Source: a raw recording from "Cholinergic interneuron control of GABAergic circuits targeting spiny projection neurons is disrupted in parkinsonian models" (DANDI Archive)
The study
The authors ask how striatal cholinergic interneurons, which release acetylcholine, act on GABAergic circuits that target spiny projection neurons, comparing healthy mice with Parkinson's disease models.

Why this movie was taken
It is one of many repeated trials, in several fields, slices and mice, collected to measure electrically evoked acetylcholine release in control and model animals. This one is a control (male C57BL/6 wild type; mouse 1, slice 3, field 2, trial 2), in a living 280 µm sagittal slice. Two-photon imaging (920 nm) of GRAB-ACh3.0, a membrane sensor that brightens when it binds extracellular acetylcholine. Left: fluorescence, fixed contrast. Right: dF/F against the 3 s before the pulse, from -20% (black) to +150% (white). One electrical pulse is logged at 4.95 s, from a bipolar electrode outside the field. The clip runs 0 to 12.28 s, 240 frames, about 0.05 s apart. The field is a 50 µm disc; black corners and central dot are unscanned. Frames are smoothed over time (three frames) and space, so brief or fine changes are blurred; flicker is photon noise. Motion and bleaching are uncorrected. No structures are labelled; any drug in this trial is not stated here.

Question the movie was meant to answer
Does extracellular acetylcholine signal change around a single electrical pulse, and if so when, where and for how long?

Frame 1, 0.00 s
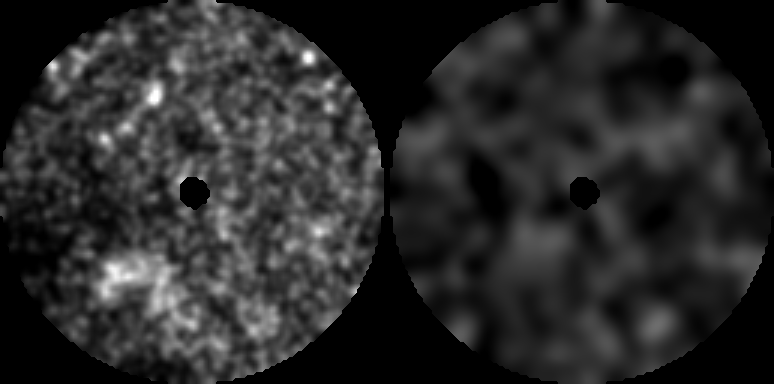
Cholinergic interneurons are only a few percent of striatal cells, but their dense axons fill the neuropil with release sites. Many fire spontaneously in slices, and acetylcholinesterase rapidly breaks down the transmitter they release, so extracellular acetylcholine reflects a balance of release, diffusion and hydrolysis. Here cell membranes carry GRAB-ACh3.0, a muscarinic-receptor-based sensor whose fluorescence rises on binding acetylcholine. The coming pulse should depolarise local axons, opening their calcium channels and triggering vesicle release. Because the electrode is not cell-specific, it will also recruit dopamine, glutamate and GABA axons, which could shape the response; the sensor reports only the acetylcholine that results.

The tissue is now at its pre-pulse baseline, almost 5 s before stimulation. Sensor-bearing membranes form a fine-grained neuropil with a few bright puncta and one brighter patch roughly 10 µm across, probably dense expression or a cell's membrane, while dim areas may hold weakly expressing cells or somata. The brightness of these structures does not by itself mean more acetylcholine. The dF/F is low and patchy, with the bright patch not standing out, so the mottling is mostly photon noise and no coordinated release is evident. Steady tonic acetylcholine could still be present, hidden within the baseline.

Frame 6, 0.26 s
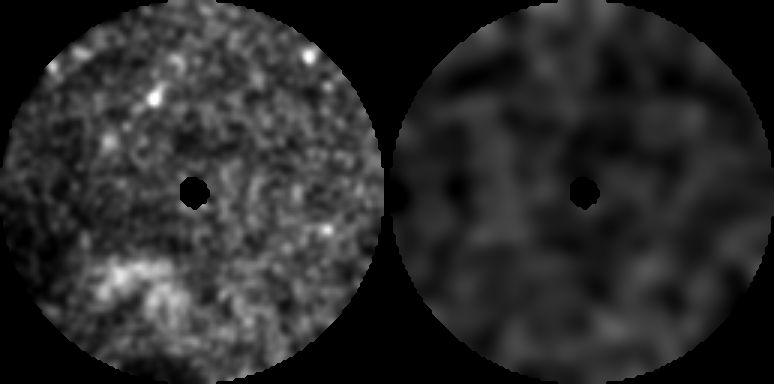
The neuropil stays at its pre-pulse baseline, with no detectable release event rising above it. Faint dF/F patches form and dissolve within one to three frames, no longer than the frame averaging alone would make them last, and do not spread from a fixed site. GRAB-ACh3.0 should take a few hundred milliseconds to dim after acetylcholine is cleared, so a real release event should brighten one place and then fade gradually. This faster reshuffling supports the earlier reading of photon noise.

The large bright patch and the brightest puncta keep their places without a matching dF/F rise, which fits stable differences in sensor expression or membrane density.

Spontaneously firing cholinergic interneurons may still be releasing acetylcholine here, with acetylcholinesterase removing it about as fast. Such a steady level would be absorbed into the baseline, and small single-site events could be lost in the noise, so the flat signal does not show that the axons are silent.

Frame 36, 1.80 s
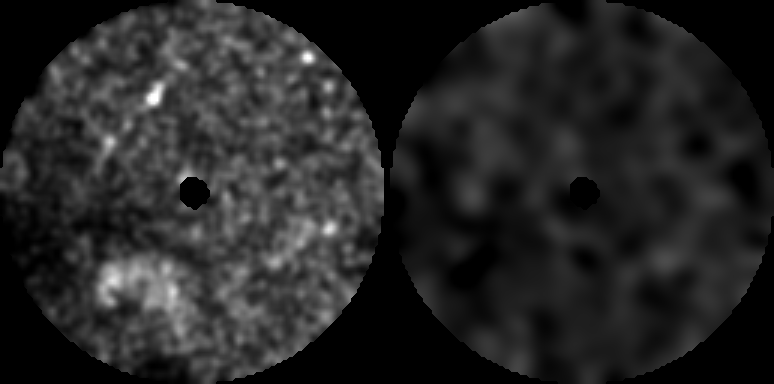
The neuropil's extracellular acetylcholine remains without a detectable release event through 1.80 s; nothing outlasts the flicker. This stretch precedes the 3 s window that defines the dF/F baseline (from about 1.95 s), and its field-average signal is slightly above that baseline, sinking from about 5% to 2%. A slow, field-wide decline this small is probably early bleaching or sensor settling under the laser, although a gradual fall in acetylcholine tone would look the same. It argues against a large drift in acetylcholine or strong bleaching between the two periods.

Cholinergic interneurons in slices typically fire at a few hertz without tight synchrony, so their scattered release would probably blend into a steady tone. A shared burst across many axons should instead brighten much of the field together, and none is seen.

The oblique row of puncta recurs in the same place, suggesting a thin sensor-bearing process, perhaps a dendrite or axon. Its uneven visibility has no lasting dF/F counterpart, so it is better explained by noise than by release along it.

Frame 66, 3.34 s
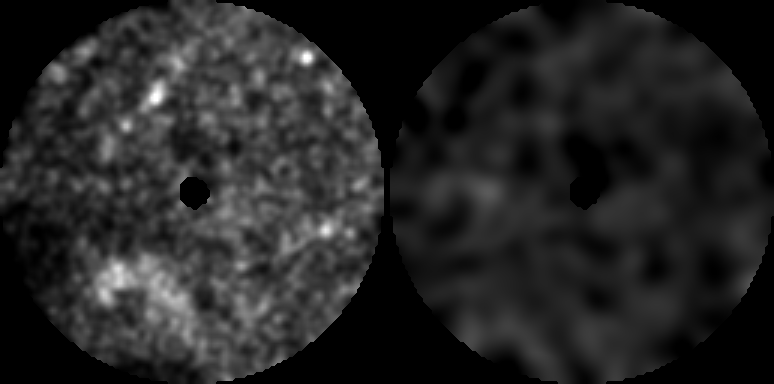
The slice remains at rest, and extracellular acetylcholine shows no coordinated rise across the neuropil through 3.34 s. Most of this stretch lies inside the baseline window, so a near-zero average dF/F is partly built in; the more telling point is that no part of the field brightens and then decays slowly.

A faint dF/F patch left of the field centre appears at 1.80, 2.31 and 3.34 s but is lost in between. Repeated release from one small axonal site could do this, but the patch changes shape and barely exceeds the flicker elsewhere. It also lies near dim, probably weakly expressing tissue, where a low baseline inflates noise in dF/F, so noise is likelier.

The large bright patch repeatedly resolves into an arc around a darker interior. That would suit a membrane sensor outlining part of a soma or large process, though no marker identifies the cell. The arc shows no lasting dF/F rise, so its brightness probably reflects sensor density.

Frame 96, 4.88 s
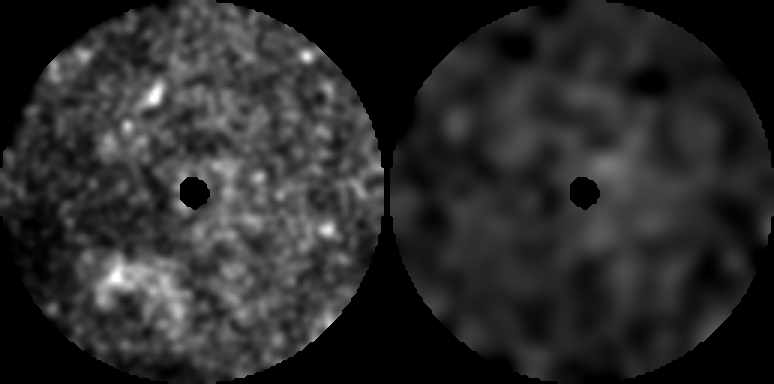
The slice stays at rest through 4.62 s, with acetylcholine release and clearance still in apparent balance: faint dF/F patches form and vanish without a slow decay. The patch left of centre does not persist after 3.34 s, which supports noise over a repeatedly active release site.

At 4.88 s the neuropil is slightly but broadly brighter in dF/F, most clearly around and just beside the field centre. This is wider than earlier flicker, though weak and seen at only one sampled moment. Its label precedes the 4.95 s pulse, but averaging over three frames can blend in the next frame, acquired around the pulse. The likeliest reading is therefore the first trace of evoked release carried backward in time, rather than axons releasing early. A spontaneous shared burst or chance noise remains possible. A sustained rise in the coming frames would favour evoked release, though the central emphasis could reflect scan order rather than where release begins.

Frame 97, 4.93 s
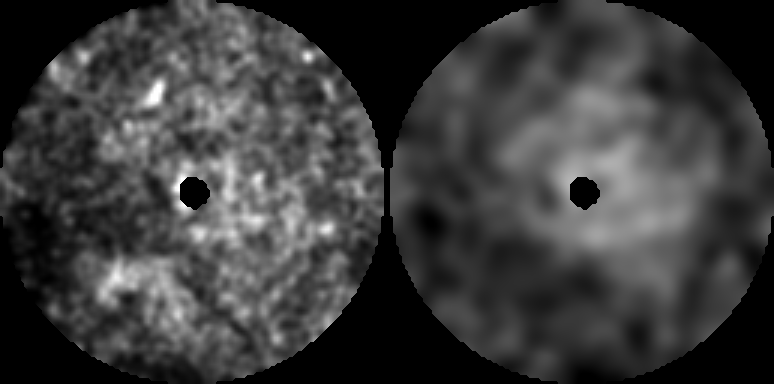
Cholinergic axons have very probably begun a synchronised release. Acetylcholine signal now climbs across a broad central region of neuropil, reaching several tens of percent dF/F within one frame, far above the earlier flicker, and raw fluorescence rises there too. This continuation of the faint 4.88 s rise weakens the chance-noise reading.

The label still falls just before the logged pulse, but temporal averaging and the time taken to scan a frame can explain that small lead, so evoked release remains likelier than a spontaneous burst. The pulse probably fires many axons almost together, and their vesicles release acetylcholine faster than acetylcholinesterase removes it.

The rise is roughly centred on the unscanned dot while the periphery lags. A scan reaching the centre later in the frame would produce this, so it should not be read as acetylcholine spreading from a central source. The large arc-shaped patch shows little dF/F increase so far, and lies mostly in that lagging outer zone.

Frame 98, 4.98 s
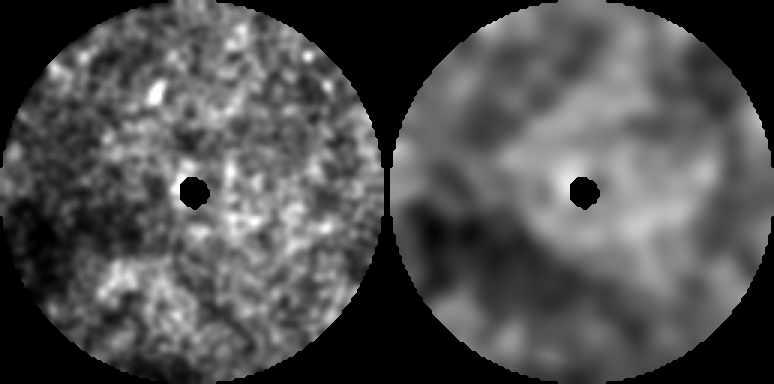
Acetylcholine released by many axons is now reaching sensor throughout most of the neuropil, and the signal is still climbing. dF/F in the central region has risen to roughly 70-100%, and much of the outer zone that lagged at 4.93 s has brightened too. This catch-up across the field within one frame supports the scan-order explanation over a wave spreading from the centre. The sustained rise, now labelled just after the pulse, strengthens the case for evoked release.

The response is uneven. A band running from the dim tissue at the left to below the centre stays near baseline, and it includes part of the bright arc-shaped patch. The dim part may contain a soma or little sensor, but the arc is well labelled, so low expression cannot explain its weak response. Perhaps that membrane has fewer release sites nearby, or holds sensor inside the cell; a later scan time or noise could also contribute. The brightest spot, beside the unscanned dot, is too brief and too close to that edge to call a release hotspot.

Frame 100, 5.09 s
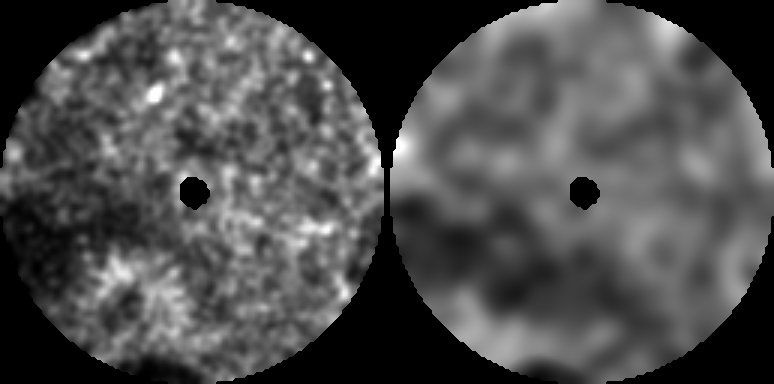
Acetylcholine signal reaches its field-wide peak at about 5.04 s, averaging roughly 56%, and clearance has overtaken release by 5.09 s, when it averages about 47%. Around the field centre dF/F falls from about 83% at 4.98 s to 54% at 5.09 s, while the outermost neuropil climbs from 50% to 65% and then eases, so the response becomes more even. A scan that reaches the centre later would catch it sooner after the pulse, and so could explain its earlier peak. Acetylcholinesterase would cut free acetylcholine quickly, and diffusion would smooth differences between sites. The central fall is steep, but a sensor that dims within a few hundred milliseconds can follow it.

The poorly responding band persists across all three frames, making the late scanning or chance noise suggested earlier less likely. The arc reaches only about 16%, and its absolute gain in fluorescence is roughly half that of neuropil, so its bright resting signal is not simply diluting a normal response. A soma or large process with few nearby release sites, or with sensor held internally, fits better. Neuropil beyond the arc does respond, to nearly 80%.

The spot beside the unscanned dot has vanished, so it was not a sustained hotspot. A patch to the right of centre recurs while fading, a possible local release site.

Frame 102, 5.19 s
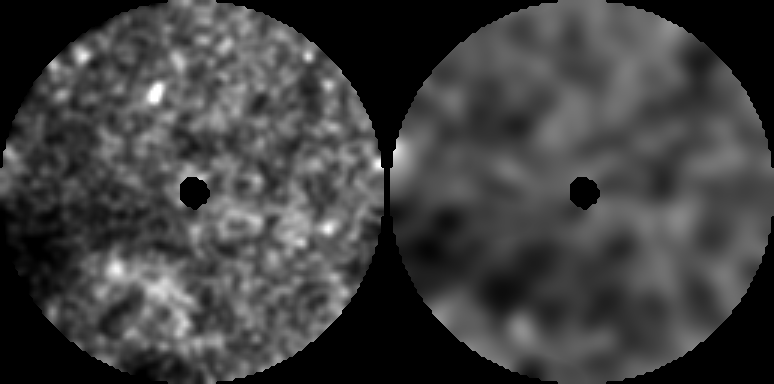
Clearance of acetylcholine is now outpacing release across most of the neuropil. dF/F in responsive neuropil falls step by step from about 50% to roughly 35% in 0.1 s (field average 47% to 32%), and raw fluorescence dims as well. The decline occurs across much of the field without a moving front, as expected if acetylcholinesterase, which is dense in striatum, hydrolyses transmitter close to where it is released. The signal is still above baseline, partly because the sensor unbinds slowly, so free acetylcholine has probably fallen further than the fluorescence.

Centre and edge now lose the same fraction of their signal, about a third in 0.1 s, and the centre lost a similar fraction just before. This makes noise or a pulse-related artefact an unnecessary explanation for the earlier central drop.

The poorly responding band persists near baseline, supporting a structural cause. The patch right of centre seen at 5.09 s no longer stands out, weakening its case as a release site. Neuropil beyond the arc stays brighter than its surroundings, at about 50%, but it also peaked higher, so a stronger local response explains this at least as well as slower local clearance.

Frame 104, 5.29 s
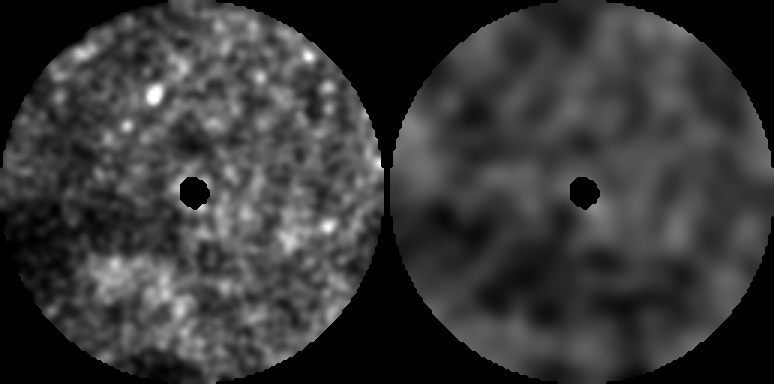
Acetylcholine clearance continues to outpace release, and the neuropil moves closer to its resting state. dF/F in responsive neuropil slips from roughly 35% to about 24% in 0.1 s (field average 32% to 22%), a smaller step than the one before, as expected when a signal decays towards baseline. There is no second rise, so any further release is too weak to offset the loss. Acetylcholinesterase probably removes most of the free transmitter, and the remaining signal may largely be sensor that has yet to unbind. In other striatal work, M2/M4 autoreceptors suppress further release from cholinergic axons; that could contribute here, but this trial cannot show it.

The fall is again field-wide, with patches near baseline now appearing in neuropil that had responded, which fits a weaker signal sinking into photon noise. The poorly responding band stays lowest, and the arc is already back at baseline. The neuropil beyond the arc remains above average, at about 38%, in keeping with its stronger peak. A patch right of centre remains slightly raised, but averaging shares data between these frames, so this is weak evidence for a release site.

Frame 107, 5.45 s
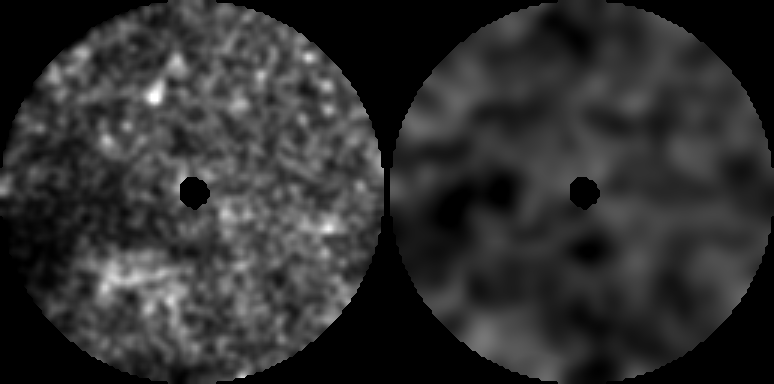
Acetylcholine clearance continues across the neuropil, with no sign of renewed release. Average dF/F falls from about 22% to roughly 12% in 0.16 s, so the signal has been halving about every 0.2 s since 5.09 s. Sensor unbinding can only stretch this tail, so free acetylcholine must have fallen at least as fast, probably through acetylcholinesterase. The evoked pulse therefore looks brief, without prolonged release.

As the responsive neuropil fades, the arc stands out less as a poor responder. The deepest lows now lie in the dim tissue left of centre, where a low baseline magnifies noise, so they need not mean acetylcholine has dropped below its resting level.

The patch right of centre no longer stands out, further weakening it as a release site. Neuropil beyond the arc holds at about 35% from 5.24 to 5.45 s while the field average falls by half. Slower local clearance could do this, although noise over its fairly dim baseline is still possible.

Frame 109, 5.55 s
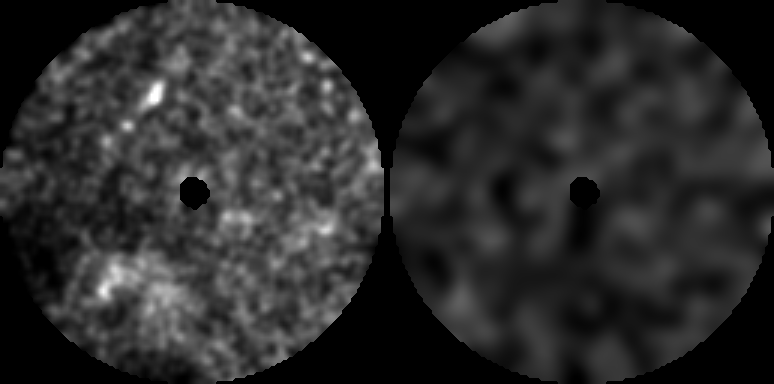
Extracellular acetylcholine is nearing its pre-pulse level about 0.6 s after the stimulus, with no sign of renewed release. Average dF/F slips from roughly 12% to 6%. The field-wide average is still above baseline, but at any one place the remaining signal is lost in the flicker, so local differences in acetylcholine can no longer be resolved. The evoked burst therefore probably came from one brief round of vesicle release, with acetylcholinesterase removing the transmitter. Any slower tail or dip below the resting tone, for instance from a pause in cholinergic firing, would need averaging over longer periods to detect.

This decay also limits how slowly the sensor can be unbinding here: a time constant of about 0.3 s at most.

The deep lows in the dim tissue left of centre shrink and partly fill in, supporting noise over a real local fall in acetylcholine. The raised patch beyond the arc drops abruptly to near the field average, which slow local clearance would not do, so noise probably explains its brief plateau.

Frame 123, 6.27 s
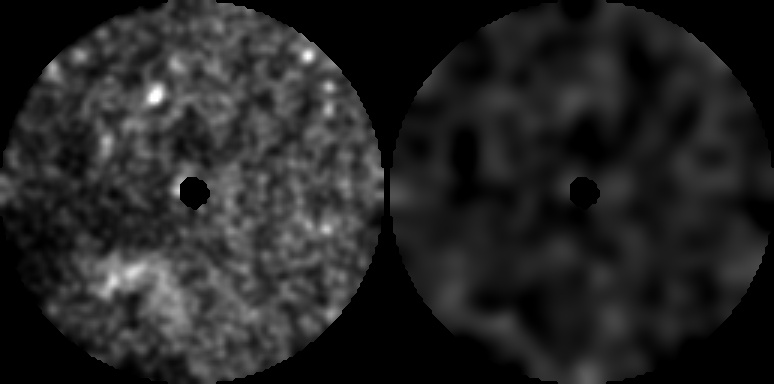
Extracellular acetylcholine has returned to about its pre-pulse level, as far as this sensor can resolve. Average dF/F settles from 5-10% to around zero by about 6.2 s, and no later field-wide rise appears. The detectable response therefore lasted roughly 0.6-1 s, its end blurred by noise and slow sensor unbinding. Cholinergic axons show no detectable second round of synchronised release, and acetylcholinesterase has probably cleared the evoked transmitter.

Faint bright and dark patches keep rearranging between moments, including in the dim tissue left of centre, so none marks a convincing local release site or dip. In other striatal work, cholinergic interneurons can pause after synchronised activation; a small drop in tone from such a pause could be hidden here, since the field does not settle clearly below baseline.

The arc and brightest puncta keep their places, so loss of focus is an unlikely cause of the decline. The arc's persistence after the transient also supports dense sensor expression rather than locally high acetylcholine.

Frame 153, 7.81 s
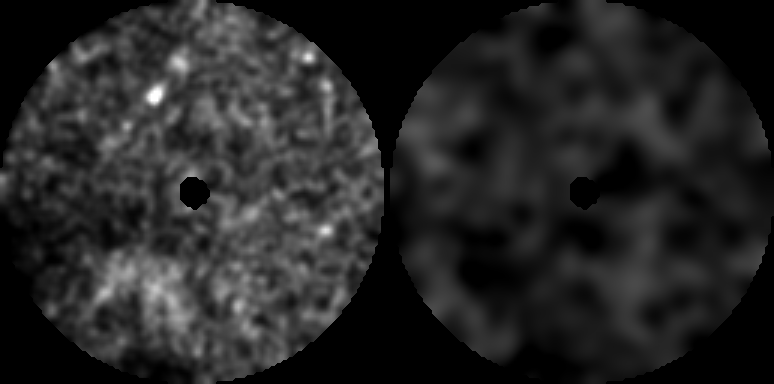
The neuropil holds near its pre-pulse acetylcholine level from about 1.3 to 2.9 s after the stimulus, with neither a delayed second release nor a distinct field-wide dip. dF/F averages about 1% below the baseline, which continues the shallow decline already under way before the pulse and supports a single brief evoked transient. In striatal slices, pauses of cholinergic interneurons after a thalamic burst of one or two spikes last roughly 0.6-0.7 s on average (PMC12187130), so any that followed would probably be over; the flat signal could equally mean that resting acetylcholine is too low here for a pause to register.

Dips recur in the dim tissue left of centre between 6.78 and 7.30 s, but they change shape and are gone by 7.81 s, when a similar one lies right of centre. Noise over a low baseline still fits better than local loss of acetylcholine.

The oblique row of puncta keeps its place, and the gaps between the puncta vary no more than noise, so whether it is one thin process remains a guess. The arc keeps its form, without a dF/F rise, so focus appears steady.

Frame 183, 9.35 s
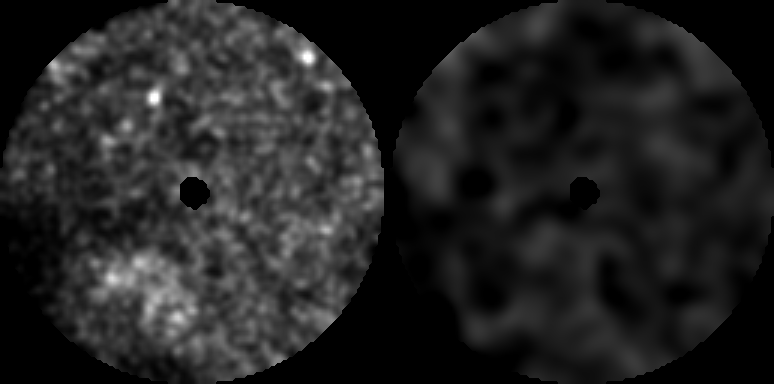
The neuropil stays close to its pre-pulse acetylcholine level to 4.4 s after the stimulus, with no delayed release and dF/F averaging about 2% below baseline across the field. Cholinergic axons may still be firing out of step, with acetylcholinesterase balancing their release, but the trial cannot measure that tone. The downward slope is gentle, no steeper than before the pulse, so it suggests slight bleaching rather than a response. It is also far too small to explain the earlier return from the peak, which was mainly acetylcholine clearance and sensor unbinding.

A dip left of centre recurs within a few micrometres of the same place at most sampled moments, though its shape varies. Averaged over this stretch the tissue there is some 5-8% below its baseline, a little lower than the field. Noise alone should produce rises there as often as dips, so my noise-only reading may be too simple; a slight tissue shift or local bleaching could add to it. A local fall in acetylcholine is less likely in such dim tissue.

The arc and the row of puncta keep their places without a matching dF/F change, so the plane of focus has held.

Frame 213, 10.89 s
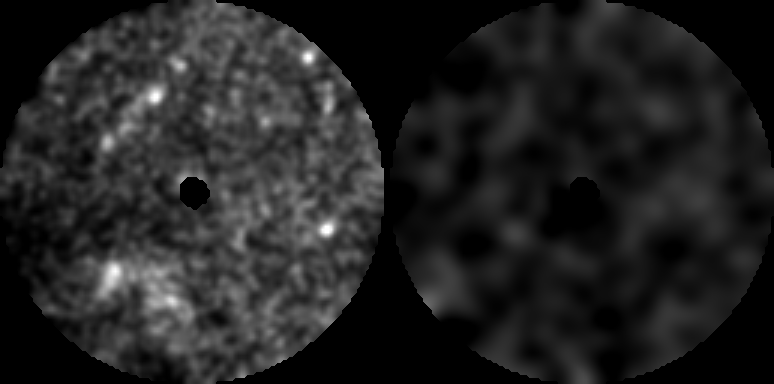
The neuropil shows no delayed release to about 5.9 s after the stimulus. dF/F averages about 3% below baseline, the latest step in a slow, field-wide decline that began before the pulse. Because it does not start with the stimulus, slow bleaching is the likeliest cause; a slight fall in acetylcholine tone cannot be separated from it. Cholinergic axons have not visibly fired together again, and any scattered spontaneous release would be hidden in the resting signal.

The dim tissue left of centre is raised at 9.61 s, and its later lows shift in place and shape, yet on average it still sits several percent below the field. That excess is close to the spread between other small regions, so noise, slight local bleaching or a small shift all remain possible.

A punctum in the neuropil right of centre is brighter at 10.38 and 10.89 s than between them. It has no matching dF/F rise that lasts, so sensor-rich membrane sampled through photon noise explains it better than local release.

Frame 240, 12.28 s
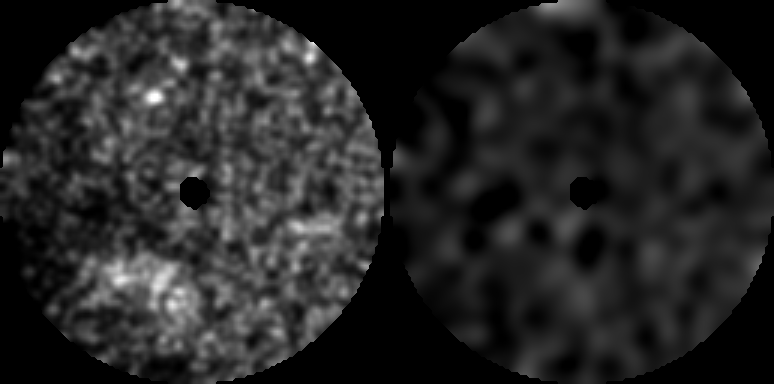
The neuropil ends the trial close to its pre-pulse acetylcholine level, 7.3 s after the stimulus, with no delayed release. dF/F averages about 2.5% below baseline, in line with the slow decline seen since the start, so it is better read as mild bleaching than as a lasting fall in tone. The last frame is grainier, probably because fewer frames are averaged at the clip's end, so the raised patch at the field's edge is not good evidence of release.

A faint raised patch recurs between the dim tissue and the arc, at 10.89 and from 11.82 to 12.28 s, but it barely exceeds the flicker. Noise over a low baseline or a slight shift of the nearby bright arc is likelier than repeated release from one site.

Overall, the pulse very probably made many cholinergic axons release together. Signal rose across most of the neuropil within about 0.1 s, to a field average of about 56% at 5.04 s, unevenly and weakest in the band including part of the arc. It then halved about every 0.2 s and returned to baseline within roughly 1 s. Rapid hydrolysis by acetylcholinesterase probably explains this brevity, but without blockers this trial cannot separate it from diffusion, autoreceptor feedback or sensor kinetics.

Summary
Striatal cholinergic axons release acetylcholine into the neuropil, where acetylcholinesterase and diffusion normally clear it; GRAB-ACh3.0 on cell membranes reports the balance. Until about 4.8 s the neuropil showed only photon flicker and a slow decline of a few percent, with no coordinated release, although steady tonic acetylcholine would be hidden in the baseline. A weak, broad rise at 4.88 s grew to 60-70% dF/F centrally at 4.93 s and about 83% at 4.98 s, and the field average peaked at about 56% at 5.04 s. Its slight lead over the logged pulse (4.95 s) fits three-frame averaging and scan timing. The pulse very probably made many axons release together. Clearance then dominated: the field average fell to about 32% by 5.19 s, 12% by 5.45 s and around zero by about 6.2 s, halving about every 0.2 s. No second release or distinct dip was detectable through 12.28 s; the signal ended about 2.5% below baseline, continuing the decline seen before the pulse, which is probably mild bleaching. Sensor unbinding probably shaped part of the decay, so free acetylcholine may have fallen sooner. Stable bright structures reflect sensor-rich membrane rather than local acetylcholine.

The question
Yes: acetylcholine signal rose transiently around the single pulse. The movie answers "when" and "how long" clearly at its resolution: onset at 4.88-4.98 s, central peak near 4.98 s, field-wide peak near 5.04 s, and baseline by about 6.2 s, giving a detectable response of roughly 1 s. "Where" is answered partly. Most of the neuropil responded, least in a band from the dim tissue at the left through part of the bright arc, most evident at 4.98-5.19 s. The rest of the neuropil also responded unevenly, in a pattern that partly repeats between frames sharing no data, so it is not only noise. It could reflect release density, or how much sensor is on the surface. The earlier rise and peak at the centre probably come from scan order, since other control trials show them too, so smoothing and scan timing still prevent locating release sites or a starting point. One trial without blockers cannot establish the release mechanism, reproducibility, or any difference from model animals.

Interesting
First, part of the well-labelled arc responded weakly, reaching about 16% while responsive neuropil reached about 60%; its absolute gain was also only about half as large, so a bright resting signal is not the whole reason. It could be membrane of a soma or large process with few nearby release sites, or sensor held inside the cell. The brightest structures in two of three other control trials also had smaller fractional responses, which mildly favours unresponsive sensor. Confidence is high that the response was weak, low about why. Averaging trials, applying saturating acetylcholine, and staining for cholinergic terminals would separate these.

Second, the signal decayed with a half-time of about 0.19 s across the responsive field without a moving front. This suggests clearance acting locally throughout the neuropil. Confidence is high for the decay, low for the mechanism. An acetylcholinesterase inhibitor should prolong it: in other striatal slices, a compound that inhibits the enzyme tripled the area of GRAB-ACh3.0 transients without raising the single-pulse peak (PMC13449880). A muscarinic antagonist would probably abolish the sensor signal itself, so autoreceptor feedback is better tested with M2/M4-deficient axons.

Third, no distinct dip followed the transient, only the slow decline that was already present. Any cholinergic pause may be brief, absent, or hidden by low resting tone. Confidence is low, given the noise and the drift. Averaged trials, with a sensor-blocking antagonist to measure tone and recordings of cholinergic firing, could test this.

